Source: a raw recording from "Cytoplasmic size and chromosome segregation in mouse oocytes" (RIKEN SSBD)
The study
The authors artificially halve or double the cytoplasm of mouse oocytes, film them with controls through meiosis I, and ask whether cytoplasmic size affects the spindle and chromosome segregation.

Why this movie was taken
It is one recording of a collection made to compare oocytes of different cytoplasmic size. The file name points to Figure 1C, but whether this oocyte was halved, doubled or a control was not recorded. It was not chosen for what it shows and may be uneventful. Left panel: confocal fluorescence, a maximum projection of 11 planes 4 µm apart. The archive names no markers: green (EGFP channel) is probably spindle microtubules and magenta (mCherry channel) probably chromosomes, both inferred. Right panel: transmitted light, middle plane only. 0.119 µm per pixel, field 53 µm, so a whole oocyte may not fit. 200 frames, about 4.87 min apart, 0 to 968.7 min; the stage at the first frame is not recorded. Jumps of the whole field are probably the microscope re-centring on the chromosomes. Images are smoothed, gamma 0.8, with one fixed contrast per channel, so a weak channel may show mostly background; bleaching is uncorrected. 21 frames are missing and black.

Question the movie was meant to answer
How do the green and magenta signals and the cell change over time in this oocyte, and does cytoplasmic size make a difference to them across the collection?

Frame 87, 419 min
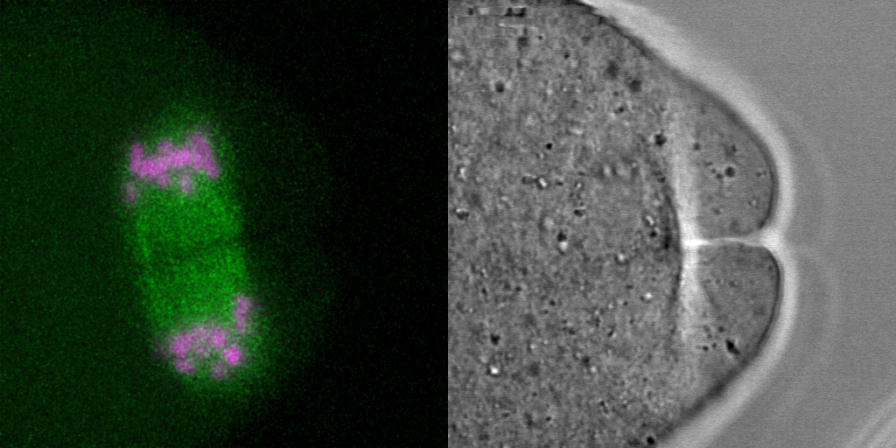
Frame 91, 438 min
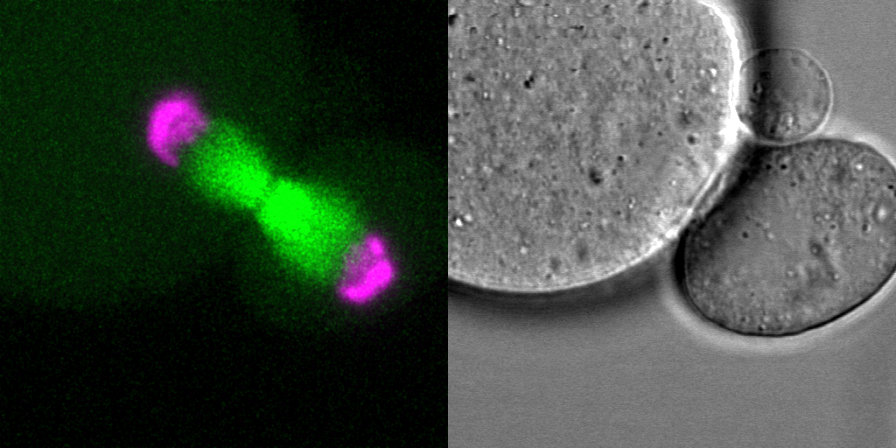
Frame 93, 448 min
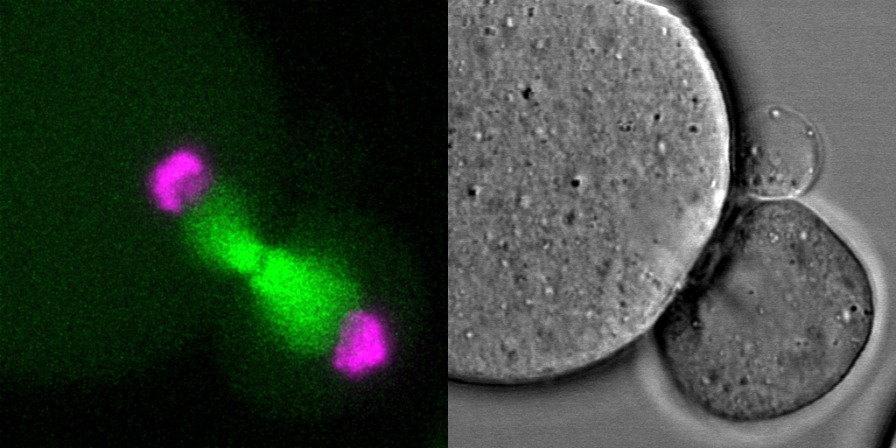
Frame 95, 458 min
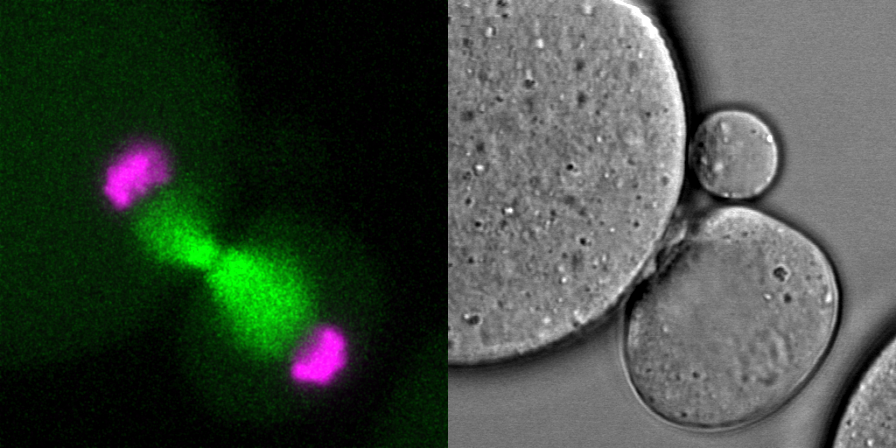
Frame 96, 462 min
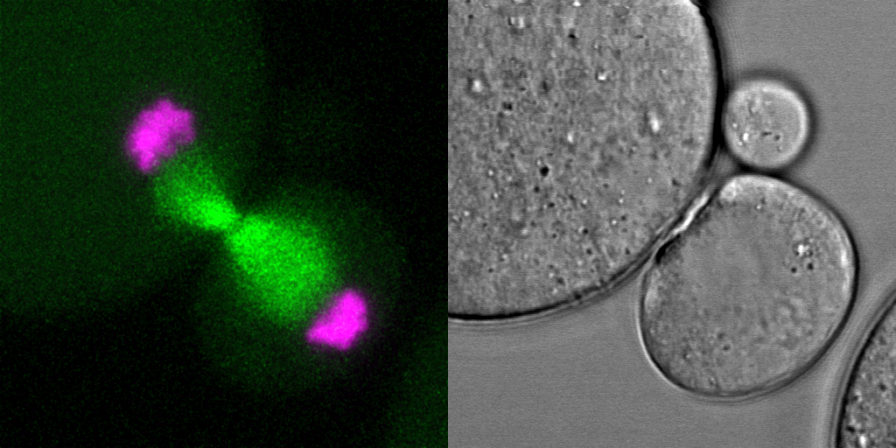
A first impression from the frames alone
Meiosis I ends by a two-lobe and rotation route: one lobe becomes the polar body, the other a chromosome-free fragment. Seen: the spindle lies parallel to the surface at 414 min. By 419 min a furrow lies between two lobes, one beside each chromosome set. By 438 min the spindle spans the boundary, one lobe is a polar body about 26 µm long and the other is an 11 µm sphere that looks detached at 458 min. Known: two protrusions followed by rotation and collapse of one are described for mouse meiosis II. Meiosis I spindles usually reach the cortex end-on. Inference: each chromosome set may induce its own cortical lobe, and one wins when rotation breaks the symmetry. The loser apparently pinches off instead of being fully reabsorbed, a permanent loss of egg cytoplasm. The route may also explain the large polar body.

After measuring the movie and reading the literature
Losing bulge beside polar body persists as sphere
When this mouse oocyte divided with its spindle lying flat under the surface, the membrane bulged into two lobes; the spindle turned so that one lobe became the polar body, while the other shrank to a ball without visible chromosomes that stayed beside the egg for more than an hour, though whether it was fully cut off is unknown.

First the limits. Severance of the sphere could not be tested: transmitted light is one plane and the fluorescence is a maximum projection. No cortical marker exists, so what makes the lobes is untested. Of four oocytes, two (this one, L33, and L2) show two lobes with one ending as a small sphere; L6 lost its side lobe; L28 cannot be read. Full rotation is measured in this oocyte only.

A mouse oocyte usually ends meiosis I by pushing one spindle end into a membrane bulge. Here the spindle lay flat under the surface: at frame 86 (414 min) its axis was 89 deg from the local radius and the homologs had just parted. One frame later the sets were 21.7 um apart, a furrow had cut in from the near side over the spindle midzone, and two nearly empty lobes bulged beside it, with a chromosome set beneath each. By frame 90 the axis was about 15 deg from the radius. The lower set entered the lower lobe, the polar body. The upper lobe shrank within a frame and became a sphere of 10-11.4 um with cytoplasmic green and no visible chromosome, steady to frame 98 and still present near frame 106.

Could the imaging have made this? The lobes, furrow and sphere are in a single-plane transmitted-light image, so projection did not create them. Projection can misplace chromosomes relative to the lobes and shortens tilted axes. Frames are 4.87 min apart and the sphere is out of focus at frame 89, so the change from lobe to sphere is not watched continuously. Re-centring is excluded by using angles relative to the surface.

The route is largely known. In meiosis II, two protrusions form, the midzone invaginates, the spindle rotates and the losing protrusion collapses (PMC8448345; PMC3179692). In meiosis I, the nearest paper, PMC6168559, reports early one-sided furrowing when the spindle is not perpendicular to the cortex and cites earlier claims of parallel spindles that rotate. What remains is small: the two-lobe stage in meiosis I and the losing lobe kept as a sphere.

Against permanent loss: L6 shows no sphere at frames 118-131, and the late dark body in this oocyte is smaller (8.1-9.0 um) and greener than the early sphere, so it may be another object. For: the dark gap at frames 95-98. At 11 um the sphere is under 1 percent of the oocyte, so even a true loss is slight. The link to a large polar body is not tested. Verdict: a real event, seen in 2 of 4 oocytes, a meiosis I case of a known route. A membrane-labelled stack through the lobe neck would settle severance.

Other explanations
1. Sphere pre-existed or is debris: under 5 percent; cortex smooth at frames 80-86, sphere forms where the upper lobe was at frames 87-90. One caveat: it is out of the focal plane at frame 89, so the link has a one-frame gap.
2. Thin neck to the oocyte or polar body, with later resorption: about 40 percent. For: one plane only, and the side lobe in L6 is not kept. Against: dark gap at frames 95-98 and an 8-9 um body at 681-847 min, if the same object.
3. Pressure bleb beside the furrow, not a chromosome-induced cap: about 25 percent; not separable without cortical markers.
4. Zona removal or halving as the cause: not required, since L2 has a visible zona and fitted radius 36-38 um; a contribution is not excluded.
5. Whole-oocyte rotation or stage re-centring: rejected for the reorientation, because the angle is taken against the local radius and the sets end on opposite sides of the surface.

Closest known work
Nearest, opened: PMC6168559. Untreated mouse meiosis I oocytes with non-perpendicular spindles furrow about 10 min earlier, in early anaphase, only at the midzone-near cortex (n = 11); near-symmetrical division follows without protrusion, extreme asymmetry with it (Fig. 8d, f captions). It cites Elbaz 2010 (not opened) for a parallel meiosis I spindle that rotates 90 deg, and describes two empty protrusions for MII. Same: parallel spindle, early one-sided furrow. Left as new: the two-lobe stage shown in meiosis I and the losing lobe persisting as a sphere.
PMC8448345 (opened): meiosis II, two protrusions, midzone invagination, rotation, losing protrusion collapses at 35-45 min. Same geometry; differs in division and in the collapse.
PMC3179692 (opened): meiosis II, unilateral furrow and cap protrusion with rotation.
PMC3690527 (opened): active Cdc42 over both protrusions in anaphase II, and over segregated homologs and the polar body in meiosis I.
PMC7341875 (opened): slow spindles furrow one-sidedly deep in the oocyte and give large polar bodies; another account of polar-body size.
PMC8836137 (abstract only): fragmentation of human embryos.

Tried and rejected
Chromosome-axis angles before frame 86: sets not separate. Free circle fits at frames 87-97 locked onto the polar body; refitted with limited radius and by hand; frames 88-89 still failed. L2 angles after frame 100: 56-88 deg and never near 10 deg, so full rotation is not shown in L2; the polar body squeezed under the zona spoils the outline, so they count neither for nor against. Green intensity as a continuity test: a maximum projection mixes thickness with concentration. L6 sphere fit at frame 105 (5.9 um) has weak contrast and its background box lies in cytoplasm. Searches found no report of the sphere and not the source paper.

